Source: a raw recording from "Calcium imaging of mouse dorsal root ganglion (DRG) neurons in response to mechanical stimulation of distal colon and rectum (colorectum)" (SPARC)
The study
The authors removed mouse colorectum with its spinal nerves and T12 to S1 DRGs still attached, kept it in Krebs solution at 32–34°C, and imaged whole ganglia while stimulating the colorectum by distension, mucosal shear and then chemicals. The aim was to characterize the chemosensitivity of colorectal afferents and locate them in the ganglia.

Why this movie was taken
It is one of many routine recordings, covering different ganglia, mice and stimuli. It shows the L6 DRG of mouse 20200321 (male, 23 weeks, zymosan group). The stimulus, inferred from the file name, is probably graded distension (15 to 60 mmHg); onset times are not recorded. VGLUT2 sensory neurons express GCaMP6f (brighter when calcium rises). Top: widefield fluorescence, reduced in size. Bottom: the same field, aligned, showing local rise over baseline relative to surroundings (black none, white 4%), lightly smoothed; it hides field-wide changes, and movement, focus shifts or debris can light it up. Rings or crescents there when tissue shifts are probably dust on the optics. 175 frames over about 35 s (timing from this mouse's other recordings), one kept in 12, so brief events may be missed. Scale unknown. Only a small share of DRG neurons serve the colon.

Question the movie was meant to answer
Do any neurons in this ganglion change their calcium signal during the recording, and if so, which and when?

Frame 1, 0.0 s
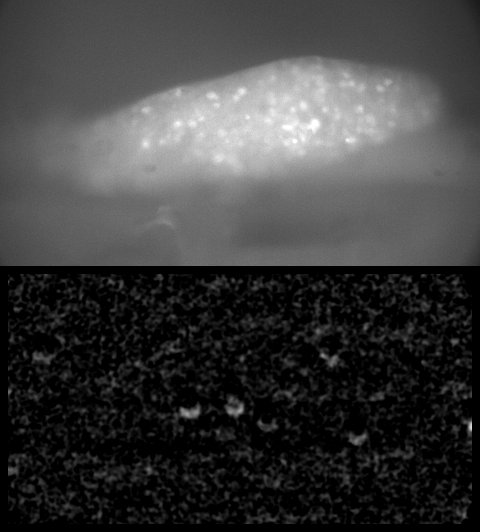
The L6 dorsal root ganglion houses the cell bodies of sensory neurons, each sending one axon branch to peripheral tissue and another toward the spinal cord. In this preparation a small share of them still innervate the attached colorectum. Stretch of the gut wall normally opens mechanically gated channels in their endings, and the resulting spikes travel up the spinal nerve. When spikes invade the soma, voltage-gated calcium channels admit calcium, which binds GCaMP6f and brightens the cell within a fraction of a second; clearance and dye unbinding then take longer. Probable graded distension would therefore test which somata receive colonic input, perhaps in fibres sensitized by zymosan.

For now the ganglion appears to be at rest. Dozens of VGLUT2-lineage somata stand out as bright spots against a diffuse glow from out-of-focus cells and fibres, but a single frame cannot separate high resting calcium from strong GCaMP6f expression or a shallow position. No soma shows a convincing rise over baseline: the few local signals are crescents opening the same way, some of them off the bright somata, as expected if the tissue sits slightly displaced relative to dust on the optics. A neuron firing should instead fill a compact, soma-sized disc.

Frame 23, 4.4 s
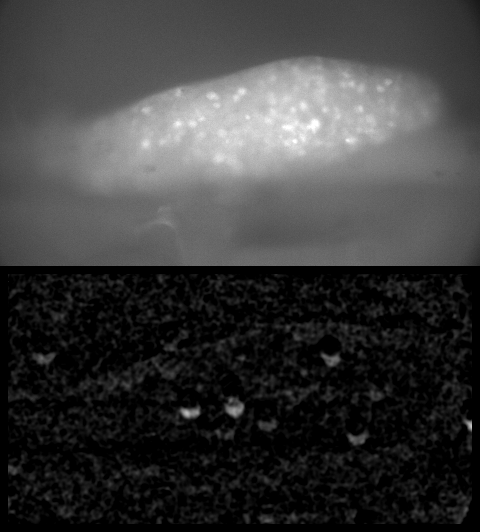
The ganglion stays quiet for these 4.4 s: no soma shows a compact rise above baseline, and the bright VGLUT2-lineage cells keep the same pattern and relative brightness. Either no effective stimulus has reached the colonic endings yet, or the few L6 neurons that serve the colon are not in view or not firing. In a similar preparation a single spike usually raised somatic GCaMP6f by more than 3% and the signal took 1–2 s to recover (PMC6513768), so even isolated spikes should span several kept frames here, although haze from out-of-focus tissue could dilute them.

The crescents hold their place, shape and strength throughout, with dark partners beside several of them. A neuron's signal should climb and decay as calcium enters and is cleared, so this steadiness strengthens the reading of dust against displaced tissue. A faint band also emerges along the ganglion's upper margin, following its outline rather than any cell, so the ganglion has probably shifted or changed focus very slightly. Whether the gut pulled on it cannot be told.

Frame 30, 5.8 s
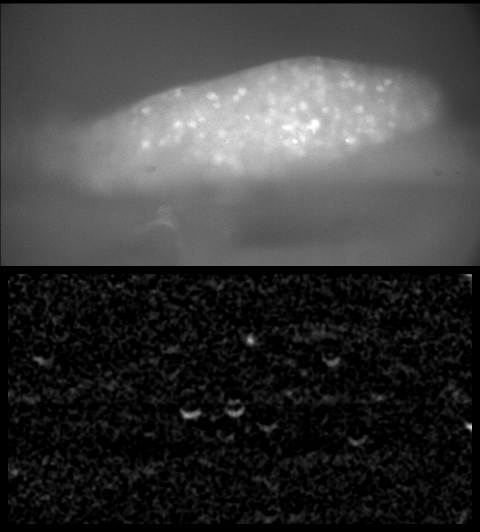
One neuron near the ganglion's upper margin has probably begun to fire. A compact, roughly soma-sized signal is just detectable there at 5.6 s and clearly brighter by 5.8 s, with no dark partner beside it. This is the filled spot expected when spikes invade a soma and calcium entering through voltage-gated channels binds GCaMP6f. The cell does not stand out in the raw fluorescence, so it may be dim at rest or lie slightly deep. With two rising frames and no decay yet, drifting debris remains possible.

The other VGLUT2-lineage somata show no clear rise yet, so this is not a ganglion-wide discharge. Colonic distension could drive it, but so could spontaneous activity, and its target is unknown.

Meanwhile the ganglion leaves the position it has held since the start: the crescents thin together and the margin band fades from about 5.4 s, just as the neuron begins to brighten. A filling colon could both pull on the attached nerve and excite its stretch-sensitive endings, although the coincidence does not prove it. Such a shift would be unlikely to light just one isolated spot.

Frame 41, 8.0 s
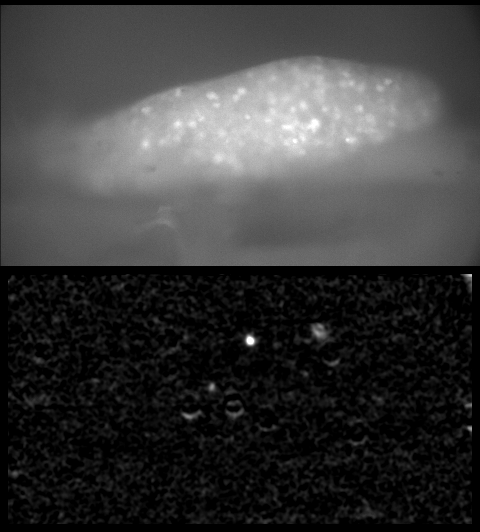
Several neurons now appear active, probably under a common drive. The first cell keeps its fixed, soma-sized signal from 6.2 to 8.0 s, at the ceiling of the display, so drifting debris is now unlikely. Its raw fluorescence climbs to about 5% above its surroundings by 6.4 s and then stays nearly flat, so it shows little adaptation. That plateau suggests continued spiking that keeps calcium entering, although slow somatic clearance could contribute.

A soma close beside it also brightens, far more weakly, by between 1 and 2% in the raw fluorescence. The ganglion is displaced by now, so this could be partly movement, but it may be a weak response.

A second, broader source near the upper margin appears by 6.2 s, strengthens by 6.6 s and then holds. Its blurred extent fits a deeper or larger soma, or a few neighbours. A slight focus change could contribute, but this patch grew while the margin band faded.

Deeper in the ganglion, a small spot shows faintly at 6.4–7.0 s, fades, and returns brighter at 8.0 s; intermittent firing is possible but unproven. Most VGLUT2-lineage somata remain quiet.

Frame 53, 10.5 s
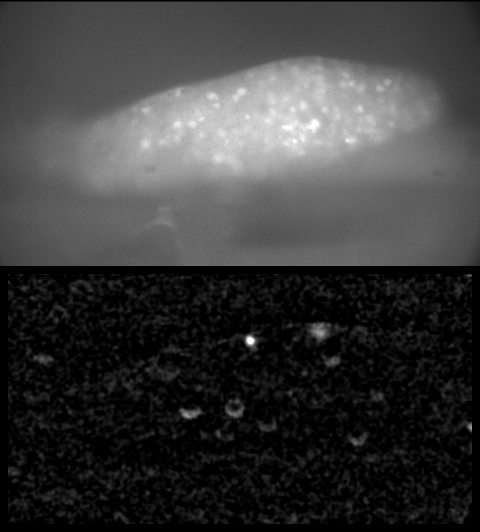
The neurons now separate into sustained and brief responders. The small deeper spot brightens to a peak near 8.4 s, is down to about half by 8.9 s and is nearly gone by 9.3 s, all without moving. That rise and fall suits a short burst of spikes followed by calcium clearance and dye unbinding, and its return to the place where it flickered earlier makes intermittent firing more likely. The first neuron, by contrast, stays close to 5% above its surroundings in the raw fluorescence until about 9.5 s and sags only modestly by 10.1 s, now almost five seconds after onset. If it clears calcium about as fast as the deeper cell, it must still be spiking, as a slowly adapting afferent would under maintained stretch.

The broad source near the upper margin also persists. At 10.5 s the ganglion jumps abruptly back to about its starting position, some five seconds after leaving it: all the crescents change shape together and a faint margin band returns beside this source, so its latest spread is not evidence of recruitment. Distending steps of 5 s are used in this kind of preparation (PMC6513768), so the jump may mark the release of one. Other VGLUT2-lineage somata show no new convincing response.

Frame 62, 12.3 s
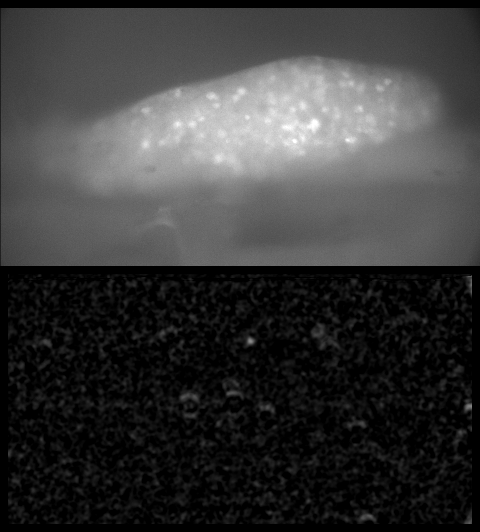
The first neuron has probably stopped or sharply slowed its firing, just after the ganglion sprang back. Its soma leaves the display ceiling and dims steadily from about 10.9 s to faint at 12.1 s, in the same place and while the crescents hold or strengthen until 11.7 s, so movement is unlikely to explain the fall. With less calcium entering, pumps and buffers can clear it while GCaMP6f unbinds. Because this loss takes little more than a second, slow clearance alone cannot explain the earlier five-second plateau; the cell was probably still spiking. A fall that starts within about 0.4 s of the return fits release of distension best, though coincident adaptation or the end of spontaneous firing cannot be excluded.

The broad source survives the return and then fades gradually from about 11 s, alongside the first neuron and before the next shift. That parallel decay favours a real calcium fall in a deep soma or a small group, though the patch is blurred and faint.

At 12.1–12.3 s the ganglion moves away again: the crescents thin and reverse direction. The first neuron rebounds slightly in the same frames, which could be movement or renewed firing. No new responder appears.

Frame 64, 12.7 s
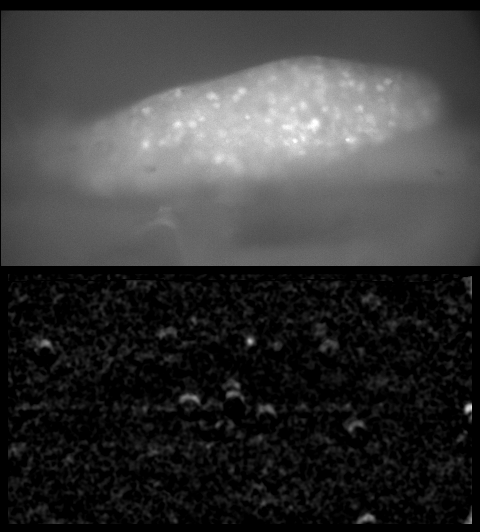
The first neuron has probably resumed firing as the ganglion is displaced a second time. After dimming for about 1.4 s its soma climbs from faint at 12.1 s through the slight rebound at 12.3 s to a brighter level by 12.5 s, then holds it to 12.7 s. It stays round, in place and without a dark partner, as expected if renewed spikes are again admitting calcium through voltage-gated channels. The rebound I called ambiguous therefore now looks more like real activity, although the ganglion is still shifting and could contribute. The displacement is about twice as large as the first, and the cell brightens with it. A second, stronger stretch of the colon would explain both, although a contraction or irregular firing cannot be ruled out.

The crescents strengthen together with dark partners as the shift completes. Where the broad source lay, a faint patch remains with a crescent beside it, so that source does not clearly return. A compact spot next to the first neuron emerges at 12.7 s, where a weak rise was measured during the first displacement; it may be a second soma starting to respond, but one frame cannot settle it.

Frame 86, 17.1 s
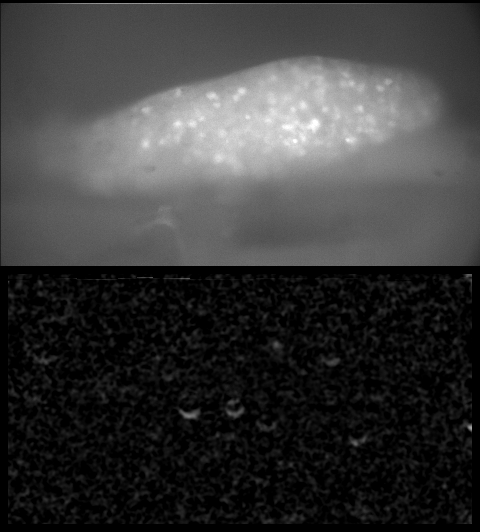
The first neuron's second bout ends while the ganglion is still displaced, and a close neighbour has joined it. The first soma brightens to the display ceiling by 13.3–13.5 s, dips near 14.5 s, recovers to a smaller peak at 14.9 s, is faint by 15.7 s and is gone by 16.3 s. The crescents barely change over that time, so the loss is probably a real calcium fall: spiking falters, recovers and stops, and pumps and buffers clear what had entered. The bout lasted about three seconds against five for the first. If the displacement reports maintained stretch, this cell adapted or failed under it, though irregular spontaneous firing would look similar.

The dim spot beside it is now a responder. It turns compact and clear by 12.9–13.5 s and persists to 16.9 s, sagging slowly and outlasting its neighbour, so it is not glow spilling from that cell. It probably keeps firing under the same maintained drive, or clears calcium more slowly.

A much smaller pair of spots near the lower margin holds steady through the displaced period and disappears with it, as displaced bright tissue would. By 17.1 s the ganglion has returned, reversing the crescents about five seconds after they last flipped. Other VGLUT2-lineage somata show no convincing response.

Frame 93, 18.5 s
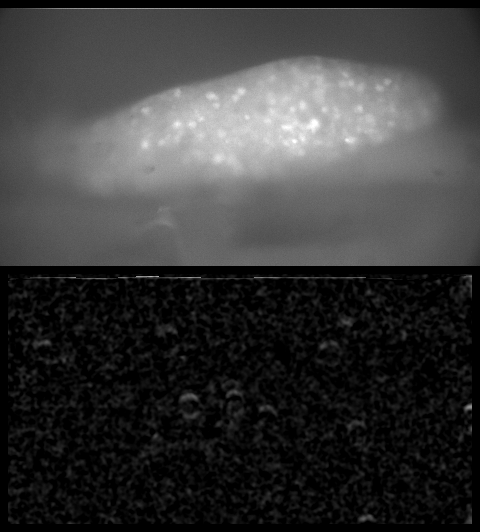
The active pair has fallen quiet now that the ganglion is back near rest. The neighbour's residual signal, still a compact spot at 17.1 s, weakens at 17.3–17.5 s and is lost in the background by 17.7–17.9 s. The crescents barely change from 17.3 to 17.7 s, so its final loss is probably a real calcium fall rather than the shift I worried about. Its spiking has likely stopped, leaving pumps and buffers to clear the remaining calcium. The first neuron shows no third bout. With both cells silent just after the return, release of a shared drive such as distension is the likeliest reading.

The deeper cell that burst near 8.4 s flickers very faintly at 18.1–18.3 s, in its old place and before the ganglion moves. Activity without displacement would suit spontaneous firing, though the signal is weak.

The ganglion itself then moves. The crescents weaken at 18.3 s and flip direction together by 18.5 s, much as they did near 12.3 s. A dim spot appears at the upper margin in that same frame, where movement easily creates signal, so it is not yet a responder. No other VGLUT2-lineage soma brightens convincingly.

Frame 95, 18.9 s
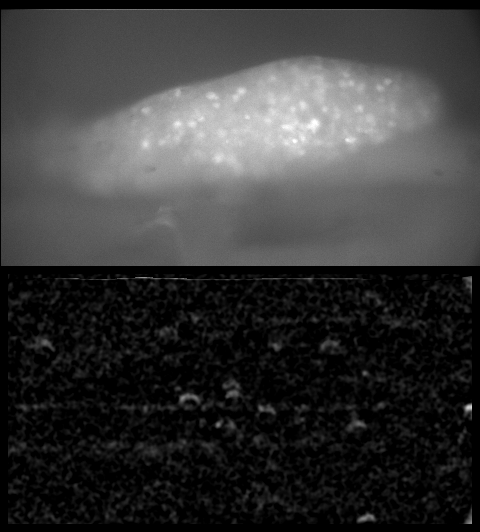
The first neuron's neighbour probably starts a second convincing bout, and a new soma lights up with it, within about 0.4 s of the ganglion's third displacement. The neighbour, silent at 18.5 s, is just rising at 18.7 s and visible at 18.9 s in exactly its earlier place. A smaller spot toward the far end of the ganglion follows the same course. Both are compact and without dark partners, as expected if spikes are admitting calcium in two somata, but two rising frames during movement leave some doubt. The first neuron itself stays silent.

The dim spot at the upper margin is gone by 18.7 s, just as the crescents strengthen together in their new direction. It was therefore probably a by-product of the shift, though a very brief calcium transient cannot be excluded.

A small signal near the ganglion's lower margin returns by 18.7 s and persists at 18.9 s. It was also present through the previous displacement and vanished on the return, and it lies close to somata that are already bright, so displacement of those cells explains it better than spike-driven calcium entry. Faint bands crossing beyond the ganglion's edges cannot come from individual neurons.

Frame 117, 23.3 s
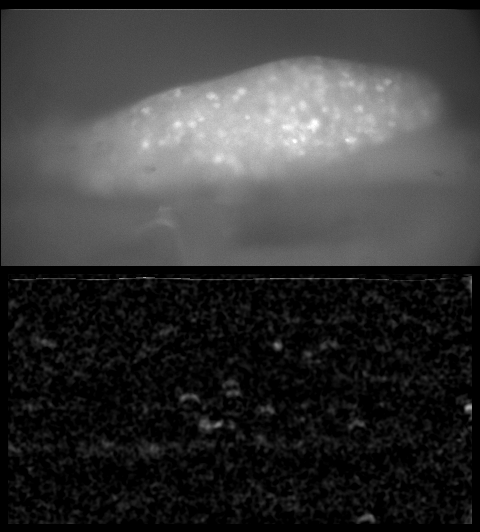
Two neurons fire through most of this third displacement. The spot I saw rising at 18.9 s is the first neuron's neighbour, active again: it is bright by 19.1–19.3 s and stays in place to 23.3 s with little decline, at roughly 2–3% in the raw fluorescence, which suggests continued spiking and calcium entry. The first neuron, which led the two earlier bouts, stays silent, so the shared drive no longer recruits it.

The far-end soma rises with the neighbour, peaks around 19.7 s, declines slowly to about two-thirds by 22.9 s and is faint by 23.3 s. The crescents hold fairly steady during most of that sag, so its firing probably adapts under a maintained drive.

Near the lower margin, a rounded patch appears beside the earlier small spot from about 20.5 s and grows steadily to 23.3 s. It creeps up while the displacement is constant, which a rigid shift explains poorly, so a slow calcium rise in one soma is possible; the adjacent bright cells and slow tissue drift keep that in doubt.

A repeated distension step reaching endings of different thresholds would suit these unequal responses. Most VGLUT2-lineage somata remain quiet.

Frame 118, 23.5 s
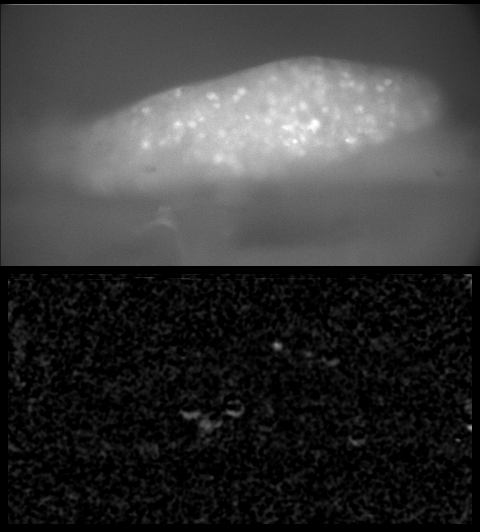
The ganglion jumps back, and the calcium signal in the first neuron's neighbour survives the jump, which strengthens the case that it is firing. Between 23.3 and 23.5 s the crescents reverse direction together, as they did near 17.1 s. Yet this soma keeps its compact shape, place and brightness. Displacement should have moved, inverted or erased a false spot, so sustained calcium entry, now over four seconds old, is the better explanation. Slow clearance could prolong it if spiking has just stopped.

The pair near the lower margin separates under the same test. The broader, rounder part stays in place through the reversal, so a real calcium rise in one soma remains possible. The smaller part beside it dims within 0.2 s, just as the tissue moves, as expected of displaced bright tissue. A very faint spot near the neighbour also stays put but is too weak to call. The far-end soma is now barely visible, having begun to fall just before the jump. No new VGLUT2-lineage neuron convincingly joins.

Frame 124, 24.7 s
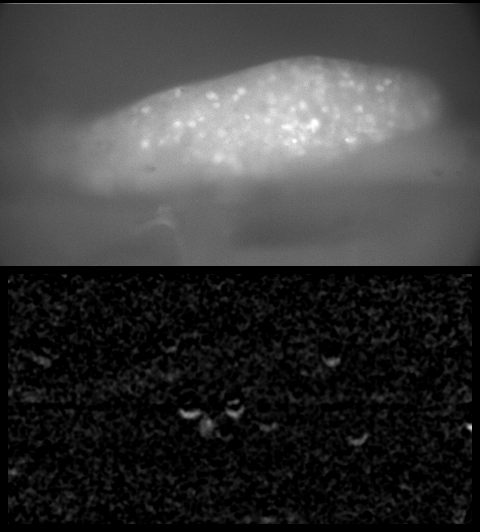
The first neuron's neighbour has probably stopped or sharply slowed its firing, again just after the ganglion returned toward rest. Its soma is still a compact spot at 23.7 s, dims by 23.9 s, is about half as bright by 24.1–24.3 s and is nearly lost by 24.7 s. The crescents strengthen together by 23.7 s and then hold almost steady, so most of this fall is better explained by calcium clearance and GCaMP6f unbinding than by movement. A decline of little more than one second, like the first neuron's, means slow clearance alone is unlikely to have sustained its earlier four-second signal. The far-end soma has also fallen silent, so both cells lose calcium around the same release.

The soma near the lower margin does not follow. Its rounded signal keeps its place and strength, so it may still be firing or clearing calcium more slowly; the bright cells and crescent beside it leave some doubt.

The faint spot near the neighbour fades. A weak, curved signal at the upper margin lies beside an already bright soma, so slight displacement probably explains it.

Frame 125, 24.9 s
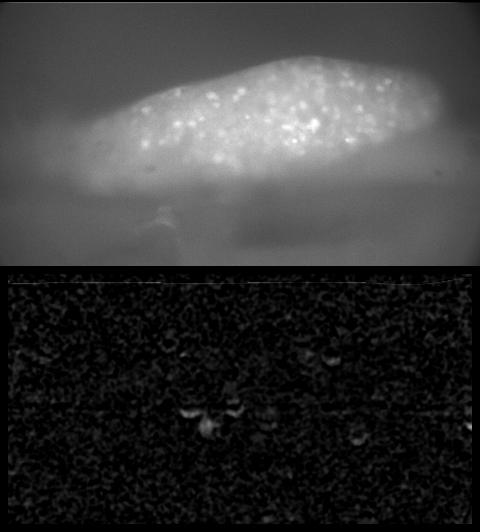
The soma near the lower margin holds its signal while the ganglion begins to shift again, which modestly favours real activity. Its rounded patch stays in place and is slightly brighter at 24.9 s than at 24.7 s, although most crescents weaken together and an edge line from realignment appears beyond the tissue. A false signal made by displacement should have weakened with the crescents. The neuron is therefore possibly still admitting calcium through spiking, or clearing it slowly; 0.2 s is too short to tell these apart, and the bright somata beside it still leave some doubt.

The first neuron's neighbour loses the last of its calcium signal, and neither it nor the far-end soma is firing detectably yet. A few very faint patches appear deeper in the ganglion and beside a crescent near the upper margin, but they rest on one frame taken as movement starts, so none yet counts as a new VGLUT2-lineage responder.

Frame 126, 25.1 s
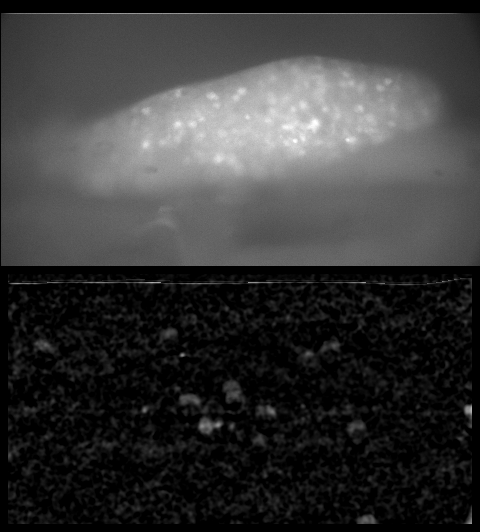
No wave of recruitment is visible here: the ganglion lurches into its fourth and largest displacement, and that movement probably creates most of the new patches. At least eight light up together within 0.2 s, some beyond the ganglion where there are no somata, and several replace crescents that have flipped from lower to upper arcs. Spike-driven calcium entry would be confined to VGLUT2-lineage somata.

The soma near the lower margin is the exception. Its rounded signal keeps its place and brightens slightly through the reversal, so it is probably still holding raised calcium, through continued spiking or slow clearance; the brightening itself could be movement.

The smaller spot beside it returns, having dimmed during the 23.5 s jump. Since it comes and goes with tissue position, displacement of the bright cells nearby is likelier than a second active neuron. A pinpoint signal near the upper margin looks too small for a filled soma. The first neuron and its neighbour are silent; the two earlier responses that followed a displacement took a few tenths of a second to emerge, so this frame comes too early to judge them.

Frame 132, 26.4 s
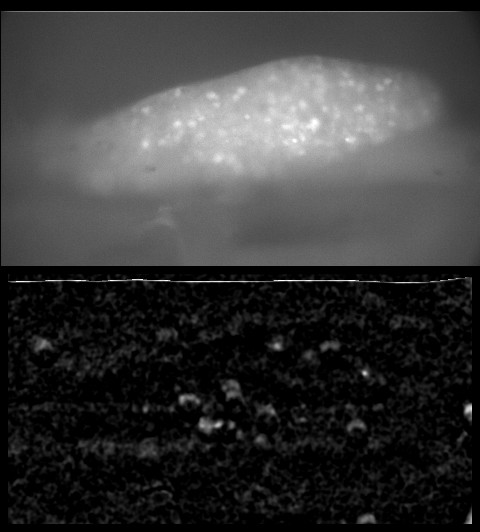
The two neurons of the previous bout fire again, within about half a second of the ganglion's fourth displacement. The far-end soma, beside an already bright cell, is visible at 25.3 s, clear by 25.5 s and then bright to 26.4 s. The first neuron's neighbour emerges near 25.5 s, brightens by 25.9 s and also holds. Both are compact, stay in place and occupy exactly the positions they held between 19 and 23 s, while the crescents change little, so renewed spike-driven calcium entry fits better than displacement. Recurrence after each of two shifts also favours a shared, repeated drive such as a distension step over independent spontaneous bursts. The first neuron stays silent.

Most patches from the 25.1 s lurch have sharpened into arcs and persist, supporting movement as their cause, while the pinpoint signal vanished within 0.2 s. The lower-margin soma's signal holds but now lies in a row of spots with dark gaps along bright cells, which weakens my case for raised calcium there.

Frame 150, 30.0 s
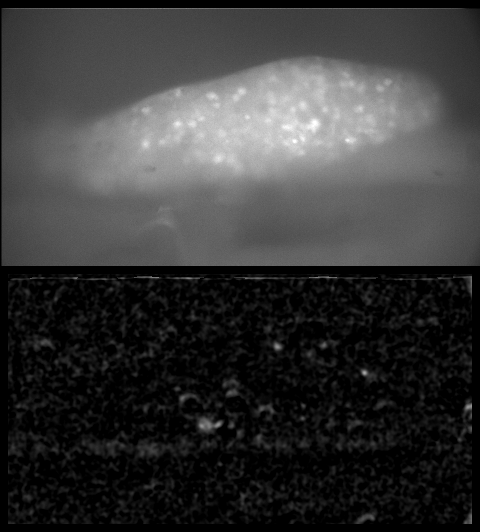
The two neurons that resumed firing near 25.5 s keep their calcium raised, now for more than four seconds. The far-end soma stays compact and nearly steady to 30.0 s, without the sag of its previous bout, while the first neuron's neighbour dims modestly by 28.8 s but remains a clear spot. Given decays of about one second in these cells, renewed spiking probably offsets calcium clearance, as in slowly adapting afferents under maintained stretch.

Movement now helps to separate signal from artefact: by 30.0 s most arcs thin or fade together as the ganglion starts to drift back, yet both somata persist in place. The rounded lower-margin signal also survives while the row of spots beside it fades, so my doubt at 26.4 s was probably too strong; its small neighbour shrinks to a sliver and still looks like displacement. The first neuron stays silent, and no new VGLUT2-lineage neuron convincingly joins.

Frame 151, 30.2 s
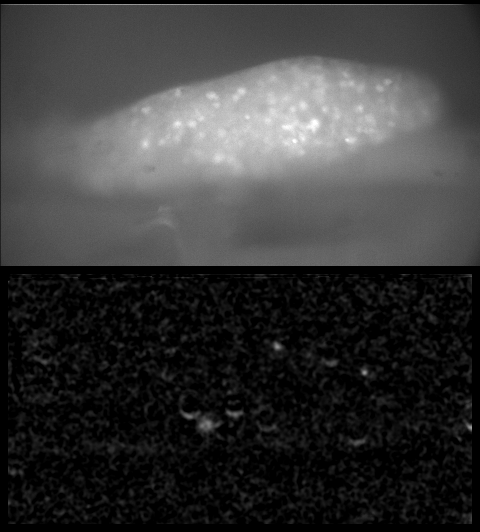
The two active neurons keep their calcium raised while the ganglion jumps back, and the lower-margin soma does too. Between 30.0 and 30.2 s the arcs flip together from upper to lower edges, yet the first neuron's neighbour stays compact, in place and as bright, just as it did at the 23.5 s jump. The far-end soma also stays put, perhaps slightly dimmer, though 0.2 s of movement is too little to call that the start of calcium clearance. Both have now been raised for over four seconds, so continued spiking up to this point is likelier than slow clearance.

The rounded lower-margin signal also survives, again allowing a real calcium rise in that soma, while its small neighbour fades with the reversal, as expected of displaced bright tissue. Two faint spots near the upper margin weaken and a lower arc appears beside one of them, so they were probably movement too. No new VGLUT2-lineage neuron joins. The return comes about five seconds after the displacement, like the earlier ones, which fits the end of a timed distension step.

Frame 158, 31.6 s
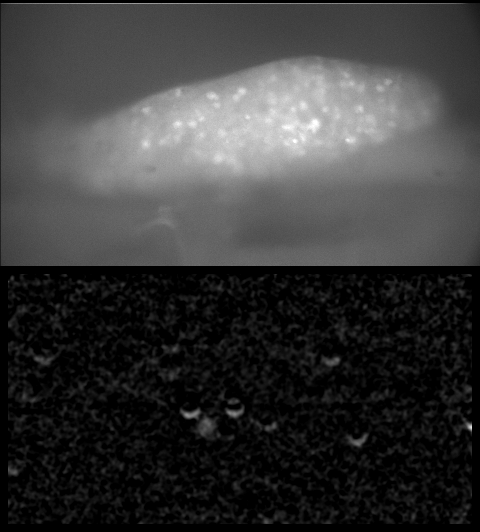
The two active neurons have probably stopped firing together, as the ganglion comes back to rest. The far-end soma dims from 30.2 s, is at about half by 30.8 s and lost by 31.4 s, while the first neuron's neighbour follows about 0.2 s later, at half by 31.0 s and barely visible by 31.4 s. The crescents strengthen by 30.4 s and then hold, so calcium clearance and GCaMP6f unbinding are likelier than movement. A recovery of 1–2 s is normal for GCaMP6f in DRG somata (PMC6513768).

Four displacements have now each lasted about five seconds: 5.4–10.5, 12.1–17.1, 18.5–23.5 and 25.1–30.2 s. The neighbour responds weakly in the first and clearly in the other three; the first neuron responds in the first two, the far-end soma in the last two. Mouse colorectum in this kind of preparation is distended at 15, 30, 45 and 60 mmHg for 5 s each (PMC6513768), so these are probably the four pressure steps, each tugging the ganglion while exciting colonic endings. No pressure record confirms it.

The lower-margin soma softens slightly but persists, so its signal may reflect slow clearance, ongoing firing or displaced tissue rather than that shared input.

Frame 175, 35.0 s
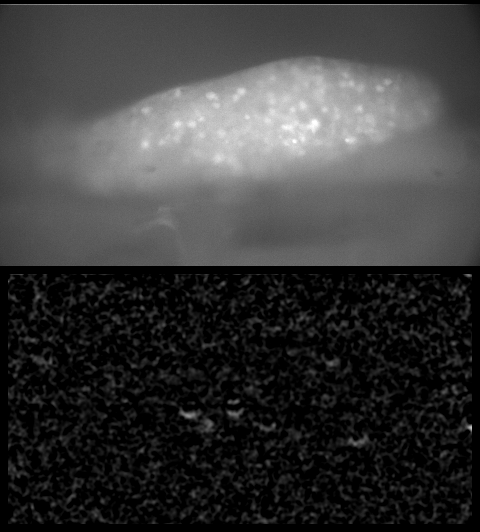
The ganglion returns to near rest: the two neurons that stopped near 31 s stay silent, and no new VGLUT2-lineage soma lights up. The crescents keep their direction throughout, so for over three seconds there is neither a jump nor a burst. Earlier rests lasted under two seconds before the next displacement, so the series appears to have ended after four. That fits my guess that a shared stimulus both moves the tissue and drives the neurons, but does not prove it.

The lower-margin soma still holds its rounded signal to 34.4 s, softening slightly, about 13 s after it appeared. Other cells here cleared calcium in about a second, so continued low-rate firing or unusually slow clearance is possible, as is residual displacement of its bright surroundings. Its shrinkage at 35.0 s coincides with weaker crescents and a grainier background, so it is not clearly a calcium fall.

Overall, about four neurons changed their calcium convincingly, three of them in bouts that began soon after successive displacements. Whether they serve the colon needs the pressure record.

